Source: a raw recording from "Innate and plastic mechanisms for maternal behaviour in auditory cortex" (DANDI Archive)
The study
Pup mice away from the nest emit ultrasonic distress calls, and virgin females can learn to retrieve them while co-housed with a mother and litter. The authors imaged calcium in excitatory or inhibitory neurons of female auditory cortex during pure tones, recorded pup calls, or calls morphed faster or slower.

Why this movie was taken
It is one of many recordings made to compare cortical responses across sounds, cell types and pup experience; it was not chosen for what it shows. EV84 is a pup-experienced (co-housed) virgin. Her right auditory cortex was imaged in vivo by two-photon microscopy, with a calcium indicator (type not recorded) in excitatory neurons; a cell brightens as calcium rises with firing. Prototypical pup calls, those with the most common interval between syllables, were played, but sound times are not stored, so no change can be tied to a call. One grey panel, 232 frames about 0.26 s apart (59.14 s), from raw frames 612-845 of 1220; time zero is the clip's start. A 3-frame running mean (0.8 s) and slight smoothing blur fast changes. Contrast is fixed, gamma 0.7; motion and bleaching are uncorrected. Scale is not recorded; orientation may be rotated or mirrored.

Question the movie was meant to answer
Which excitatory neurons, if any, change in brightness while prototypical pup calls are played, and how?

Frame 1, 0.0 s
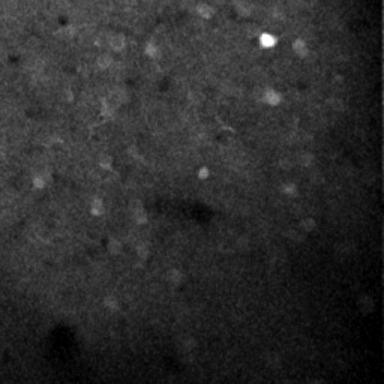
Excitatory neurons of auditory cortex are being watched here in a living mouse, each carrying a calcium indicator. Sound reaches these cells through the thalamus and from cortical neighbours. When a neuron fires, voltage-gated channels admit calcium, which binds the indicator and brightens the cell within a fraction of a second, then fades over about a second or more as calcium is pumped out. In other auditory cortex recordings, only a minority of excitatory cells respond strongly to a given sound, partly because inhibition keeps firing sparse. The experiment asks which cells respond to pup calls with typical timing in a virgin female that has lived with pups.

At this moment most neurons look quiet: scattered cell bodies stand only slightly above the haze of surrounding axons and dendrites, and some show a dimmer centre, as expected when the indicator stays out of the nucleus. The neuron in the close-up is moderately bright, with a hint of a process leaving its body. One compact cell nearby is far brighter; it could be firing, but it may equally be overfilled with indicator or unhealthy, and a single frame cannot separate these. The dark elongated gap is probably a blood vessel, which excludes the indicator.

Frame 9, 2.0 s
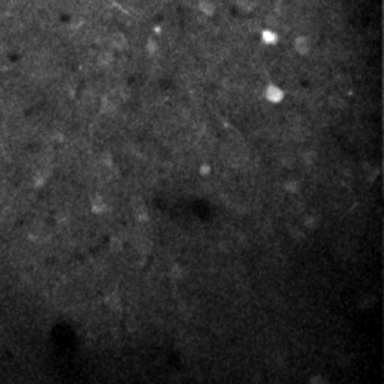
The neuron in the close-up probably fires a short burst. Its soma more than doubles in brightness between about 0.3 and 1.0 s and stays near that level through 2.0 s, as expected when calcium enters faster than pumps clear it. Two dendrites appear with the soma, as they would if action potentials spread back into them, and by 1.0 s the cytoplasm forms a bright ring around a dimmer nucleus, as an indicator largely kept out of the nucleus would show.

The tissue moves too, but later. The whole population starts to slide together only from about 1.5 s, after this rise is complete, so displacement does not explain it. Breathing or a body movement probably shifts the brain from then on, which can account for the cell's blurrier, more evenly filled profile and for small neurite profiles that appear by 2.0 s. A thin curved neurite in mid-field had already faded to a dot before the slide, so falling calcium may explain it better.

No other soma shows a comparable rise. The very bright compact cell begins to leave the display ceiling, which could be calcium clearance or the start of the movement; its high brightness therefore need not be a resting level.

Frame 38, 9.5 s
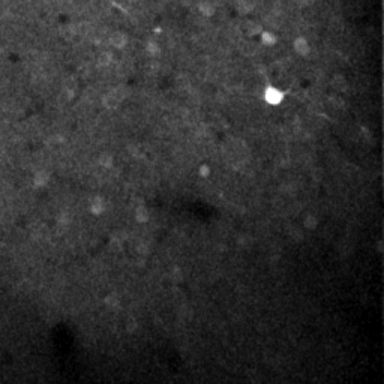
The neuron in the close-up now probably fires repeatedly. It dims from 2.0 to about 5 s, as expected when pumps clear calcium after a burst, then brightens abruptly between 5.1 and 6.1 s to the display ceiling. Part of the soma slips below the ceiling around 8 s and fills again from 9.0 to 9.5 s, so a second volley probably tops up the calcium. Two dendrites stand out from the soma, consistent with spikes spreading back into them.

Movement explains this poorly. The tissue is displaced most near 4 s and then slides back; steady somata elsewhere dim by roughly a third at that moment and recover by about 7 s, so the focal plane did change briefly. None gains anything like the close-up neuron, which keeps a similar outline. Firing is therefore the better reading, though a call cannot be identified as the trigger.

The compact cell dims smoothly through the whole interval, falling by more than half, and does not recover when the tissue returns. That is the course of calcium clearance after an earlier burst, rather than of fixed resting brightness or lost focus. A ring-shaped soma beside the lower dark gap brightens briefly near 5.6 s and again near 8 s, probably two short bursts of its own.

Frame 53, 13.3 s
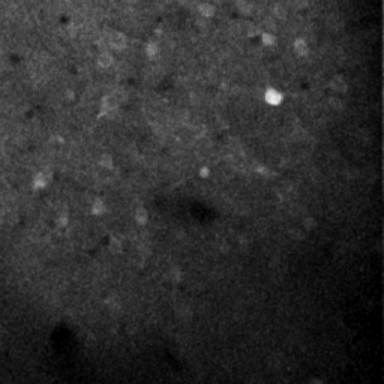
The neuron in the close-up is probably slowing or stopping its firing, so pumps and exchangers can now clear calcium faster than spikes admit it. Its soma stays at the display ceiling through 10.8 s, then dims gradually until uneven texture shows inside it by 13.3 s. Clipping hides when the decline began. The cell is still the brightest in the field, so calcium has not returned to baseline.

Both dendrites fade around 11.3 to 12.0 s. The tissue twitches briefly near 10 s, but afterwards other somata and the background texture hold steady, so falling dendritic calcium is a fair reading; thin dendrites often clear it sooner than the soma.

A curved neurite lights up in mid-field by 11.8 s, peaks near 12.3 s and is nearly gone by 13.3 s. With its surroundings unchanged, it is probably a dendrite or axon carrying a brief calcium signal, although so thin a process could also be revealed by a very slight change of depth. At 13.3 s a soma at the far side of the field starts to brighten and a faint patch appears elsewhere, both candidates for activity. Nothing yet suggests a shared population response.

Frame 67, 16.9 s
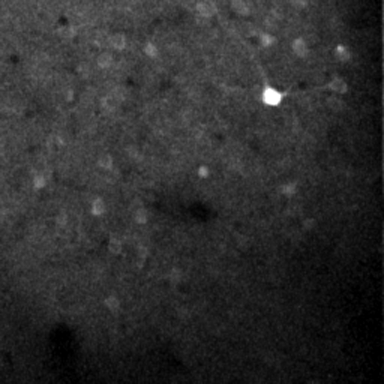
The neuron in the close-up probably fires another strong burst. Its soma dims to about 15 s as calcium is cleared, then climbs from 15.6 s to the display ceiling by 16.4 s and stays there at 16.9 s. This slow fall and abrupt rise is the shape of a calcium transient: entry during spikes is fast, removal slow. Two dendrites reappear with the soma, consistent with spikes spreading back into them, and the longer one is traced farther at 16.9 s.

The other somata and the background texture barely change over these seconds, so the dendrites are probably revealed by their own calcium rather than by a change of depth. A thin branched neurite elsewhere lights up only around 16.1 to 16.6 s, probably a brief signal in another cell's process.

The far-side soma completes a small transient, peaking near 13.8 s and fading by 16 s. A soma with a bright spot at the field's edge rises by 16.4 s, as the close-up neuron does, and a dim soma and a ring-shaped one begin to show by 16.9 s. Several cells may therefore be starting to fire within about a second, by shared input or by coincidence.

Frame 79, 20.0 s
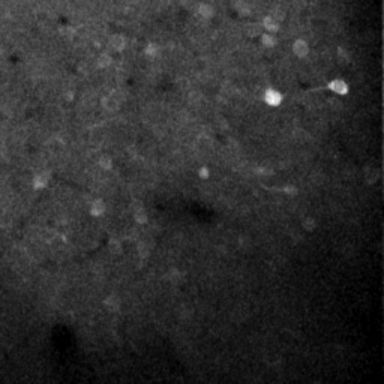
A second excitatory neuron now probably fires a strong burst. The ring-shaped soma faintly visible at 16.9 s brightens sharply by 17.4 s, peaks near 18 s and is only slightly dimmer at 20.0 s. Its outline hardly changes and its surroundings stay steady, so firing fits better than refocusing. Its cytoplasm outshines its nucleus, as expected of an indicator largely kept out of the nucleus, and a process brightens with the soma. That process points toward the first neuron, but this does not show a synapse.

The first neuron, in the close-up, is meanwhile clearing calcium: its soma loses its uniform glare from about 17.9 s and is textured by 20.0 s, while its dendrites fade. The second neuron's rise begins a little over a second after the first's, so shared input is possible, but so is coincidence.

Another soma, just beyond the compact cell at the upper edge, rises from 17.2 s with a process of its own, peaks at 18.4 s and has lost about half that gain by 20.0 s. This fast rise and slower fall make it a probable third active cell. A curved neurite that lights up near 20.0 s is probably a brief signal in a single process, since nothing around it changes.

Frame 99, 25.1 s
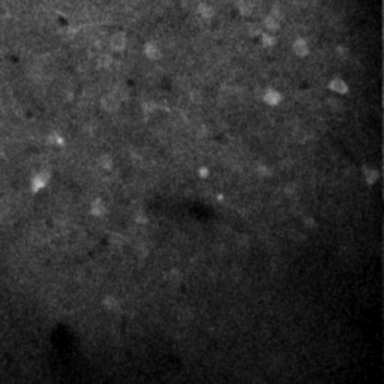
Both neurons that fired most strongly are now probably quiet or firing little, so pumps and exchangers are drawing their calcium down. The first dims steadily to 25.1 s, halving about every three seconds. The second loses its process by 21.8 s, falls until about 24 s and then edges up slightly at 25 s, perhaps from a few spikes. Decay this slow outlasts a brief transient, so sparse spikes or a slow indicator may be prolonging it.

A third neuron, the soma with a bright spot at the opposite edge of the field, probably fires. It brightens from 22.5 s, peaks around 23.0 to 23.3 s and then dims partly, while the first two keep falling or stay low, so these cells are not simply rising together.

A triangular, pyramidal-looking soma emerges at 20.7 s, peaks near 21.4 s and has lost about half its gain by 23.3 s, the course of a short burst. The soma at the upper edge rises again at about the same time, peaking near 22 s, and so does the edge soma with a bright spot seen near 16.4 s. The tissue shifts slightly at 21.8 s, which may exaggerate these gains but cannot produce their slow decay. Two small bright spots rise at 25.1 s, probably brief signals in neurites.

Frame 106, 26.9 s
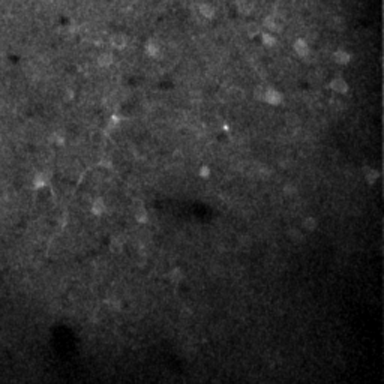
Activity now appears mainly in thin processes, while the strongly active somata stay quiet. Two small bright profiles, one beside the dark gap, peak near 25.4 s and fade by 26.4 s. As they fade, a long curved neurite and a compact, branching structure light up between 26.1 and 26.9 s, and a bright dot in mid-field strengthens to 26.9 s together with a faint soma beside it. The edge soma near the second neuron also brightens from about 26.1 s.

The background texture and the steady somata hold their places and brightness throughout, so these are probably brief calcium signals in separate dendrites, axons and a few cells, each on its own timetable. A slight change of depth could still help reveal the thinnest processes, but it would not leave everything else untouched.

The third neuron goes on dimming while a process shows below its soma. A back-propagating burst should have brightened that soma too, so the process may belong to another cell, or carry a local dendritic signal. The first two neurons also dim smoothly, as expected while pumps and exchangers clear their calcium.

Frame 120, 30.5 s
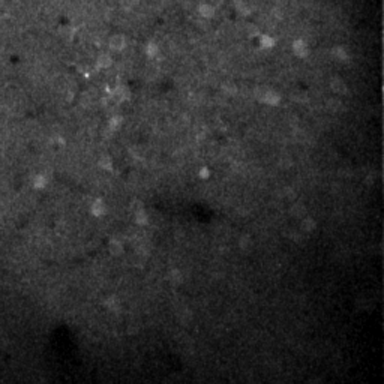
The first neuron is probably still quiet, with its calcium approaching rest: its soma keeps dimming through 30.5 s along the same slow curve, without a new abrupt rise. Clearance alone can account for this, and its shrinking outline may just be the soma sinking into the haze around it. The third neuron loses its bright spot by 28.2 s and then stays steady, so it is probably near rest too.

Elsewhere a few cells and processes signal briefly. The curved neurite, the branching structure and the mid-field dot fade by 28.2 s. A thin oblique neurite appears from 28.2 to 28.7 s. Two bright points, probably neurites cut crosswise, rise together at 28.7 s, dim by 30.0 s and return together at 30.5 s, while the tissue around them holds still. Such paired flicker fits two branches of one neuron, or two cells sharing input, becoming active twice.

A ring-shaped soma near the lower dark region brightens only around 27.9 to 28.4 s, and the edge soma peaks near 29 s and falls away by 30.5 s. Both probably fire briefly. None of these events spreads to the population.

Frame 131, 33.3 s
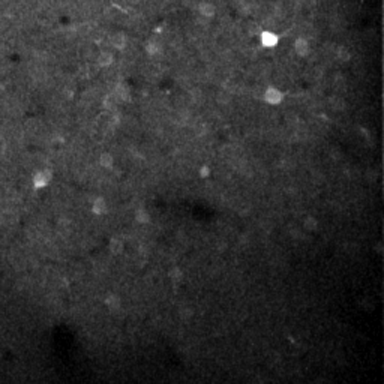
The compact neuron probably fires a strong burst. Its soma, low and steady until 30.7 s, brightens abruptly to the display ceiling by 31.7 s and stays there through 33.3 s, while dendrites stand out from it around 32 s. That fits rapid calcium entry and spikes spreading back into the arbor. This is the cell that was very bright at the start and then faded over several seconds, so its earlier brightness was probably an earlier burst.

The first neuron, in the close-up, does not join at once. Its soma stays at its lowest level so far until 32.8 s and only then begins to brighten, showing a rounded soma with short processes at 33.3 s, about two seconds after the compact cell. The third neuron has a small rise near 32.3 s and a larger one starting at 33.3 s. Three active cells now overlap, by shared input or by coincidence, while most somata change little.

A short neurite between them lights up as two points joined into a line near 32 s and then fades, probably a brief signal in one process. The tissue shifts slightly near 33 s, as other neurites emerge, so refocusing may sharpen the newest rises; it cannot explain the compact cell's.

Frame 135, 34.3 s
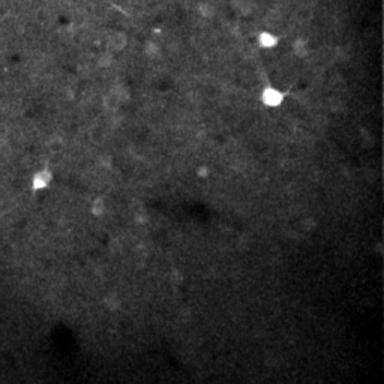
The first neuron, in the close-up, now fires a clear burst: its soma climbs from moderate brightness at 33.3 s to the display ceiling by 34.3 s. A climb lasting about a second suggests several spikes adding calcium faster than it is cleared. The cytoplasm brightens first, around a dimmer nucleus that is almost masked by 34.1 s; clipping and out-of-focus cytoplasm probably explain this better than indicator entering the nucleus.

Two of its processes brighten with the soma, as back-propagating spikes would cause. The longer, probably a dendrite, runs past the compact neuron rather than ending on it at 34.1 s, so it gives no hint of contact between the two.

The third neuron roughly doubles in brightness over the same second, gaining a bright spot and a process from 33.5 s, so it is probably firing too, almost in step with the first. The compact neuron stays at the ceiling, hiding any change. The tissue is slightly displaced, and the longer process blurs at 34.3 s, but other somata gain little, so activity looks sparse rather than population-wide.

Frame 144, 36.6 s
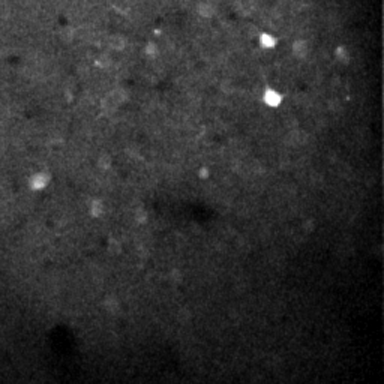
The first neuron, in the close-up, is probably past the peak of its burst but still heavily loaded with calcium. Its soma stays at the display ceiling throughout, while its processes are clearest at 34.8 s and then fade, the longer one shrinking to a stub by 36.6 s. Thin dendrites often clear calcium faster than a soma because they have more membrane for their volume, so the burst may be ending. The compact neuron starts to slip off the ceiling, so its calcium is probably falling too.

A fourth soma, the one with a bright spot near the field's edge, is faint at 34.3 s, rises fast to about 35.2 s and dims slowly to 36.6 s. Brief firing fits this fast rise and slow fall, and steady neighbours argue against a change of depth.

The third neuron loses its bright spot and process by 36.6 s, leaving a dimmer, more even soma. Its fall is smooth and begins soon after its peak near 34.5 s, as expected of calcium clearance. Activity therefore passes through a handful of cells within about four seconds, each rising at its own moment, while most somata stay unchanged.

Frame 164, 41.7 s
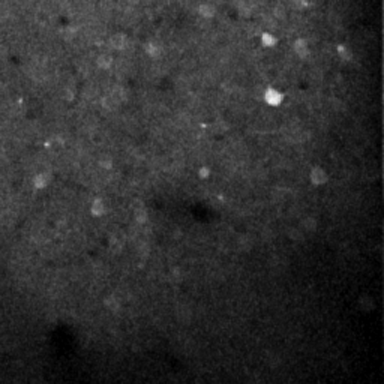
The first neuron, in the close-up, probably fires again partway through an interval otherwise ruled by clearance. Its soma comes off the display ceiling near 38 s and falls by 39.4 s, then rises sharply to near the ceiling by 40.4 s, with its dendrites showing again, and dims once more to 41.7 s. The tissue jerks slightly near 38.7 s, which may deepen the dip, but it has settled before the rebound begins, and refocusing would not push the soma so far above its earlier decline. A few new spikes are the better reading.

The compact neuron and the third neuron do not share this rebound. Both dim smoothly to 41.7 s as pumps and exchangers clear their calcium, so neighbouring cells are free to diverge.

A long branching neurite lights up along its whole length at 37.4 s and fades within a second, probably one process carrying a brief signal. By 41.7 s the fourth soma brightens again and a ring-shaped soma on the same side of the field appears, together with several small neurite profiles. The steady background makes brief firing in a few cells more likely than a new depth of focus.

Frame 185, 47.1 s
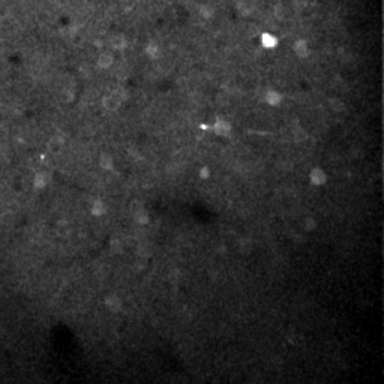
The compact neuron probably fires a fresh burst while its close neighbour clears calcium. The neuron in the close-up dims steadily from 41.7 to 47.1 s, as expected if few spikes now oppose the pumps. The compact cell drifts down until about 45.1 s, then jumps to the display ceiling by 46.6 s and stays there. These two cells can therefore diverge; whether the dimming one follows after a delay cannot yet be judged.

Several weaker cells also probably fire, each on its own schedule. A faint mid-field soma and the bright dot joined to it, perhaps its dendrite, brighten from 42 s, sag by about 45 s and brighten again by 46.6 s, with a thin neurite close by doing the same. The ring-shaped soma that appeared at 41.7 s peaks near 42.2, 44.6 and 46.4 s. The fourth soma peaks near 43.8 s and then fades, and the third neuron has a small transient near 44.8 s.

The peaks do not line up, and steady somata and background texture do not change with them. A moving focal plane would brighten such structures together, so repeated firing in separate neurons is the better reading.

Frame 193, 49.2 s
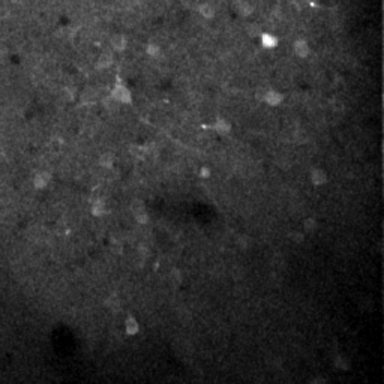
The compact neuron is still loaded with calcium, and its dimming neighbour does not follow. The compact cell begins to slip from the display ceiling but is still very bright at 49.2 s, so clearance has probably started. The neighbour, in the close-up, stays low and dims a little more, over three seconds after the other's jump. Near 33 s it had risen about two seconds after the compact cell, so any shared input does not recruit both every time.

A small bright profile and a curved neurite light up near 48 s and fade, as a bright dot near the field's edge disappears, probably brief signals in single processes.

By 49.2 s a pyramidal neuron is starting to fire. Its soma, until now only a faint ring, sharpens and brightens with a probable apical dendrite, and a long thin process shows from its far side. A distant ring-shaped soma brightens within the same half second, and another edge dot peaks then too. The mid-field and vessel-side somata do not join, and the background stays steady, so this looks like a few cells firing close together rather than a new depth of focus; shared input or coincidence could bring it about.

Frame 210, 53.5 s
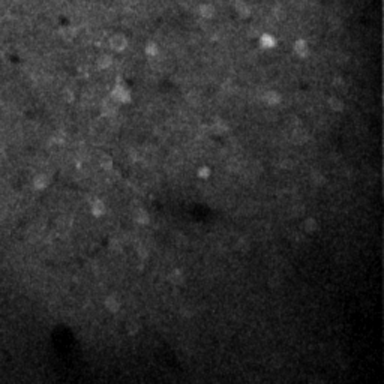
A pyramidal neuron probably fires a brief burst as the two strongest cells clear calcium. Its soma and apical dendrite brighten sharply between 49.2 and 49.9 s, and a long thin process, a basal dendrite or axon, shows from its base over the same moments. The soma then dims gradually, losing about half its peak by 53.5 s while soma and apical dendrite stay in view, as expected of quick calcium entry and slower removal. The long process fades within about a second, sooner than the soma, as its larger membrane for its volume would allow.

The compact neuron that burst near 46 s dims throughout, its calcium falling by about two fifths by 53.5 s, so its firing has probably stopped. Its neighbour, in the close-up, keeps dimming without a new burst.

The distant ring-shaped soma peaks at 49.4 s and fades by 50.7 s, a shorter burst than the pyramidal cell's. A mid-field neurite flickers between 49.4 and 51.2 s, and a curved profile below the pyramidal cell lights up only around 52.0 to 52.7 s. Both probably carry brief signals, since steady somata and the background do not change with them.

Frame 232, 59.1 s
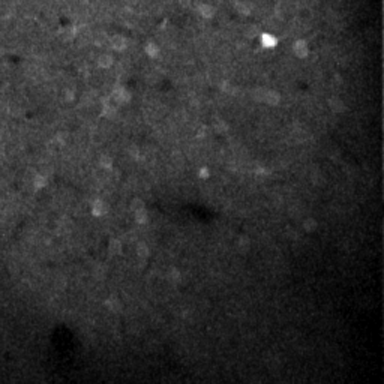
The compact neuron that burst near 46 s probably fires again. Its soma dims slowly to 57.3 s as calcium is cleared, then jumps to the display ceiling by 58.1 s, with a process briefly visible, and remains very bright at 59.1 s. Refocusing explains such a large gain poorly, because nearly all other somata barely change. The neighbour in the close-up remains dim and blurred, so it does not join within about a second; the clip ends too soon to exclude a later response.

The pyramidal neuron keeps fading and loses its apical dendrite, as expected while calcium is cleared. Smaller events continue around it: a curved profile below that cell brightens around 55.3 to 56.3 s, a ring-shaped soma with a process beside the close-up neuron near 57 s, and neurites with a bright spot near 58 s, each then fading. With the background steady, these are probably brief signals in single cells and processes.

Overall, strong probable firing recurs in a few excitatory neurons, sometimes overlapping and sometimes not, with short events in several weaker ones. Without sound times none can be called pup-call responsive.

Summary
Sound drives auditory cortex through thalamic and cortical input. When an excitatory neuron fires, calcium enters quickly and brightens its indicator, then pumps and exchangers clear it more slowly. Activity here was sparse and spread over separate moments. Two neighbouring neurons dominated. The close-up neuron probably burst near 0.6, 5.5, 16, 33.4 and 39.8 s. The compact neuron was already loaded with calcium at the start, faded over more than ten seconds, and probably burst near 31, 45.4 and 57.7 s. Each could sit at the display ceiling for several seconds, with dendrites standing out, consistent with back-propagating spikes.

Other cells fired less often. A ring-shaped second neuron burst once, near 17 s; a third, at the far side, near 23 and 34 s; and a pyramidal cell near 49.5 s. Several weaker somata had briefer transients, and thin neurites lit up for about a second. The tissue moved clearly from about 1.5 to 8 s and slightly near 10, 22, 33 and 39 s. At other times steady somata and background held still, so most later appearances are probably activity rather than changes of depth.

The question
Partly. The movie shows which neurons change, but not whether calls cause it. The compact and close-up neurons change most, then the second, third and pyramidal neurons and some weaker cells, all with abrupt rises and slow falls. Most somata, including the small round one above the vessel-like gap, change little. In a recording of the same field during pure tones, the compact, close-up, third and pyramidal neurons also show large transients, so their firing is not exclusive to pup calls. Without sound times, spontaneous and call-evoked firing cannot be separated. In awake rats too, sounds typically drive strong firing in under 5% of auditory cortex neurons at once (PMC2214813).

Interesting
1. The two brightest neurons mostly fire apart. The close-up neuron followed the compact one by about two seconds near 33 s, but not near 45 or 58 s, and it burst near 5.5, 16 and 40 s without it. Across twelve somata, near-coincident onsets were no more common than chance. A shared call-locked drive is therefore not evident, though one minute has little power. The full recording with sound times would decide.

2. Calcium stays high for seconds and in the strongest cells halves only every two to three seconds. This could mean sustained firing that outlasts single syllables, or a slow indicator. Trained mice have a sparse set of auditory cortex neurons that fire prolonged bursts to the learned sound (PMC7459331), but cells here that also burst during tones need not be of that kind. I am fairly confident of the slow fall, not of its cause. Unclipped traces, indicator identity and cell-attached recording would separate these.

3. Short neurites and pairs of points light up repeatedly at the same places, for instance two together near 29 and again near 31 s. They may be dendritic or axonal branches of active cells outside the plane. Confidence is moderate, because thin processes are the most sensitive to small depth changes. A calcium-insensitive marker and a reference depth stack would test it.

